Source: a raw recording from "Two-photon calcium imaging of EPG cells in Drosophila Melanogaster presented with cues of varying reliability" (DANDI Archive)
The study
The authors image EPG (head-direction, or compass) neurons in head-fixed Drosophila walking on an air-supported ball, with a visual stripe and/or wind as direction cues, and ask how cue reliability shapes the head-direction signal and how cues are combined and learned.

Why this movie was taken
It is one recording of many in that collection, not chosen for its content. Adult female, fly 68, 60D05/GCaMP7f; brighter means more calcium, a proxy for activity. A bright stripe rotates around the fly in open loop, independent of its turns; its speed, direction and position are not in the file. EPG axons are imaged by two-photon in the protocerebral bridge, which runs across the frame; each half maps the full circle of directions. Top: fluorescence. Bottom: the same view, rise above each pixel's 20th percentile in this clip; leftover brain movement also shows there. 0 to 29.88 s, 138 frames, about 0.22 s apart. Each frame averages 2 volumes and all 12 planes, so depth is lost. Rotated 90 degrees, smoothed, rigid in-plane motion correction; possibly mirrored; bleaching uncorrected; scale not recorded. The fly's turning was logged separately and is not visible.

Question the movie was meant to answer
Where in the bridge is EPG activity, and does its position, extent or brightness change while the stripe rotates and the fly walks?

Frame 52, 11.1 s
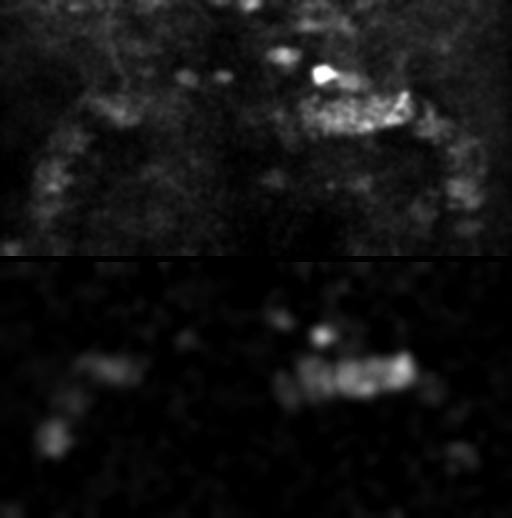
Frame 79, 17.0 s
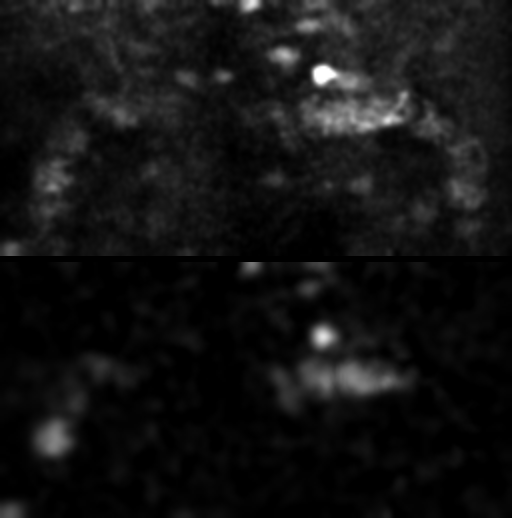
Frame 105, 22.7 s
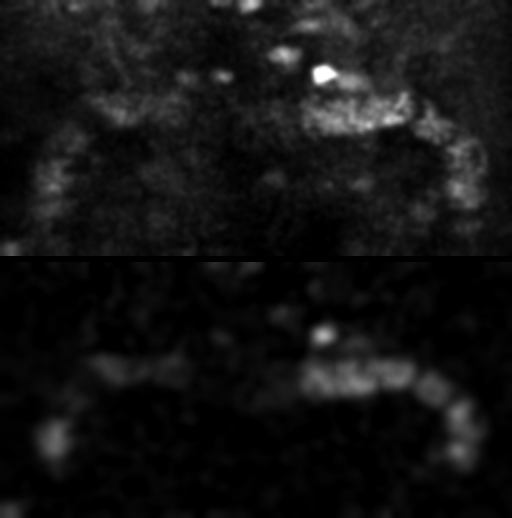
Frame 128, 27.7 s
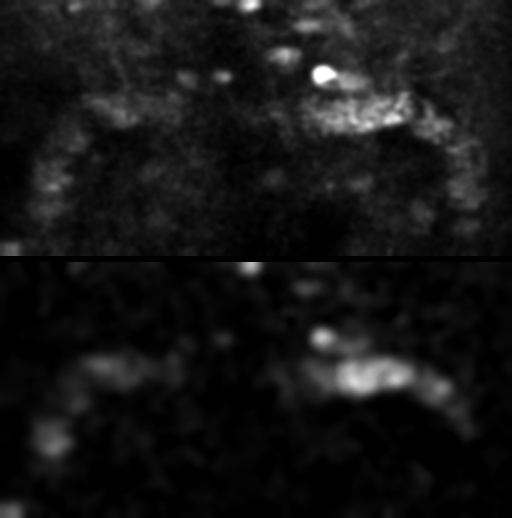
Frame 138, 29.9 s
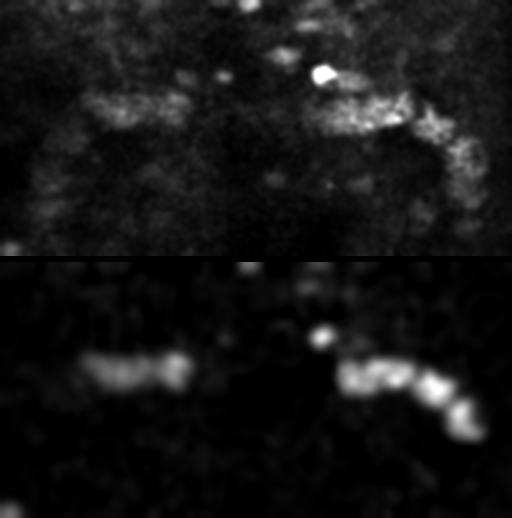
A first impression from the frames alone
Bump restarts as two foci on either side of a dark bend, in both halves at once. At 10.0, 17.9, 21.8, 23.8 and 29.4 s the second inner arm and outer arm are raised while the bend between them is dim. At 10.0, 17.9 and 23.8 s the first half shows two matching patches, so brain movement is an unlikely cause. A faint second outer tip comes first at 9.4, 15.3, 19.6 and 21.2 s, as if a weak second wave runs from the tip inward while the stronger one starts in the inner arm. One local bump should not have two peaks. Inference: the old bump may run on weakly over the map's edge while the cue lights a new one, or the bump may split and travel both ways round the ring. Averaging two volumes over a fast move could blur two positions together, but would not by itself favour both flanks over the bend.

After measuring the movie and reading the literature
Fly compass activity reappears in two places
In one fly watching a circling stripe, compass activity left one direction and, in 11 to 12 of 13 cycles, reappeared first in two separate places on either side of the opposite direction before filling the gap between them.

Single volumes, stripe position and training history could not be examined, so the cause stays untested. What follows is one fly.

EPG neurons hold the fly's direction as one patch on a ring, drawn out twice along the protocerebral bridge. The first reader saw the patch return as two, with a dim bend between.

The pixels support this. After unrolling the bridge and scaling each region to its own range, activity alternates at about 185 deg/s between one pole and the bend. At switch-on both flanks rise before the bend, in both halves, in 11-12 of 13 cycles. A single bump at constant speed never did this in simulation, though one that jumps or reverses was not simulated. The left half is weaker: in the one-step rise test it passes 0.1 in only 4 of 13 onsets, and two onset frames have almost no trough on the right. The dip itself is not diagnostic.

Could averaging two volumes, or 12 planes, have made it? In the main movie partly, since a cycle spans only nine frames. The same fly at about 63 deg/s is the better check: the flanks lead the bend in both halves at 4 of 4 onsets, by 0.07-0.47 s, and in the best event the foci stay apart for about 0.9 s. Some of those leads are shorter than a frame.

It does not generalise so far. Fly 63 mostly sweeps one way, the closed-loop fly shows no event in 183 frames, and fly 62 shows flanking foci that do not close on the bend.

The reader's interpretation is partly right: two foci, but the tip-inward one probably continues the rotation and the inner-arm one runs backwards. Most returns run bend, inner arm, midline, though 3 of 13 show a dip as well.

Causes are open. The backward focus is faster at the faster cycle in three of the slow onsets, suggesting visual drive, possibly through a partly mirror-ambiguous map; the fourth slow onset is less clear. An attractor that lags and jumps half a turn fits about as well. Conflict with the fly's own turning remains possible.

The paper fits one bump per time point; its open-loop data are in Extended Data Fig. 7, which I could not see. The nearest paper opened, PMC5440168, describes one bump per bridge half. What is left as new is two foci per half at switch-on, in one fly. Searches found no report, but the classic bump-jump papers were not available.

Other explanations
- One fast bump blurred by averaging two volumes and by calcium decay: about 10%. Against: rise order not reproduced and slower-movie foci last several frames in the best event. Only constant-speed bumps were simulated, so a single bump that jumps or reverses within a frame is not excluded for the main movie.
- Plane timing within a volume (about 0.11 s) and the 12-plane mean: about 3%. Against: the bend region R5 is late on but not late off, and slower-movie delays exceed 0.11 s in most half-onsets. Not excluded without planes.
- Brain movement: about 2%. Against: shifts under 0.3 px and ring-matched patterns in both halves; a small cycle-locked shift is present.
- Fly's own turning against the stripe, one focus following each: about 20%. Against: backward focus far faster than the roughly 10 deg/s turning in the main movie. In the slower movie, with turning of about 15-30 deg/s, it stays open.
- Wrong glomerulus boundaries or overlap: affects exact ring positions (L6 and R8 are poor), less likely the order.

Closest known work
- PMC12321575 (opened in parts): same data set; one-bump fits; nearest source. No two-focus switching in the text read.
- PMC5440168 (opened, passages): nearest known result opened. The bridge normally holds two EPG bumps, one per half, each ring bump about 100 deg wide, and it cites cue jumps resetting the bump. Left as new: two foci within each half, either side of the destination, in one fly.
- PMC11446847 (opened, passages): contralateral input to ring neurons, a possible basis of mirror ambiguity; no EPG splitting in the passages read.
- PMC12724720 (opened, passages): plasticity of cue tethering; no split bump in the passages read.
- PMC9584540 (abstract only): theory of several bumps.
- Kim et al. 2017 and Seelig and Jayaraman 2015 on bump jumps: recalled, not opened. They may already contain a transient two-bump state.

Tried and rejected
- Dip-only test: a one-bump simulation also makes dips.
- One against two von Mises: two favoured in 37/112 main, 28/90 same fly slower, 18/84 fly 63, 2/183 closed loop; not specific, since wide flat bumps also favour two.
- Forward/backward ring spectrum: weaker/stronger 0.74-0.86 in fly 68, but also 0.55-0.67 in the one-way fly 63; leaks from uneven sampling, so not used for the mechanism.
- Ring-bin joint rise: main 9 and 12 frames, fly 63 3 and 6, fly 62 10 and 17, closed loop 0 and 0. Most main hits are centred on the near pole (8 and 12), only 4 and 3 on the bend, so this supports leaving the near pole to both sides more than convergence on the bend. The slower movie gives no hits at lag 1 and needs longer lags.
- Counting fly 62 as a repeat: withdrawn, because its foci do not close on the bend.

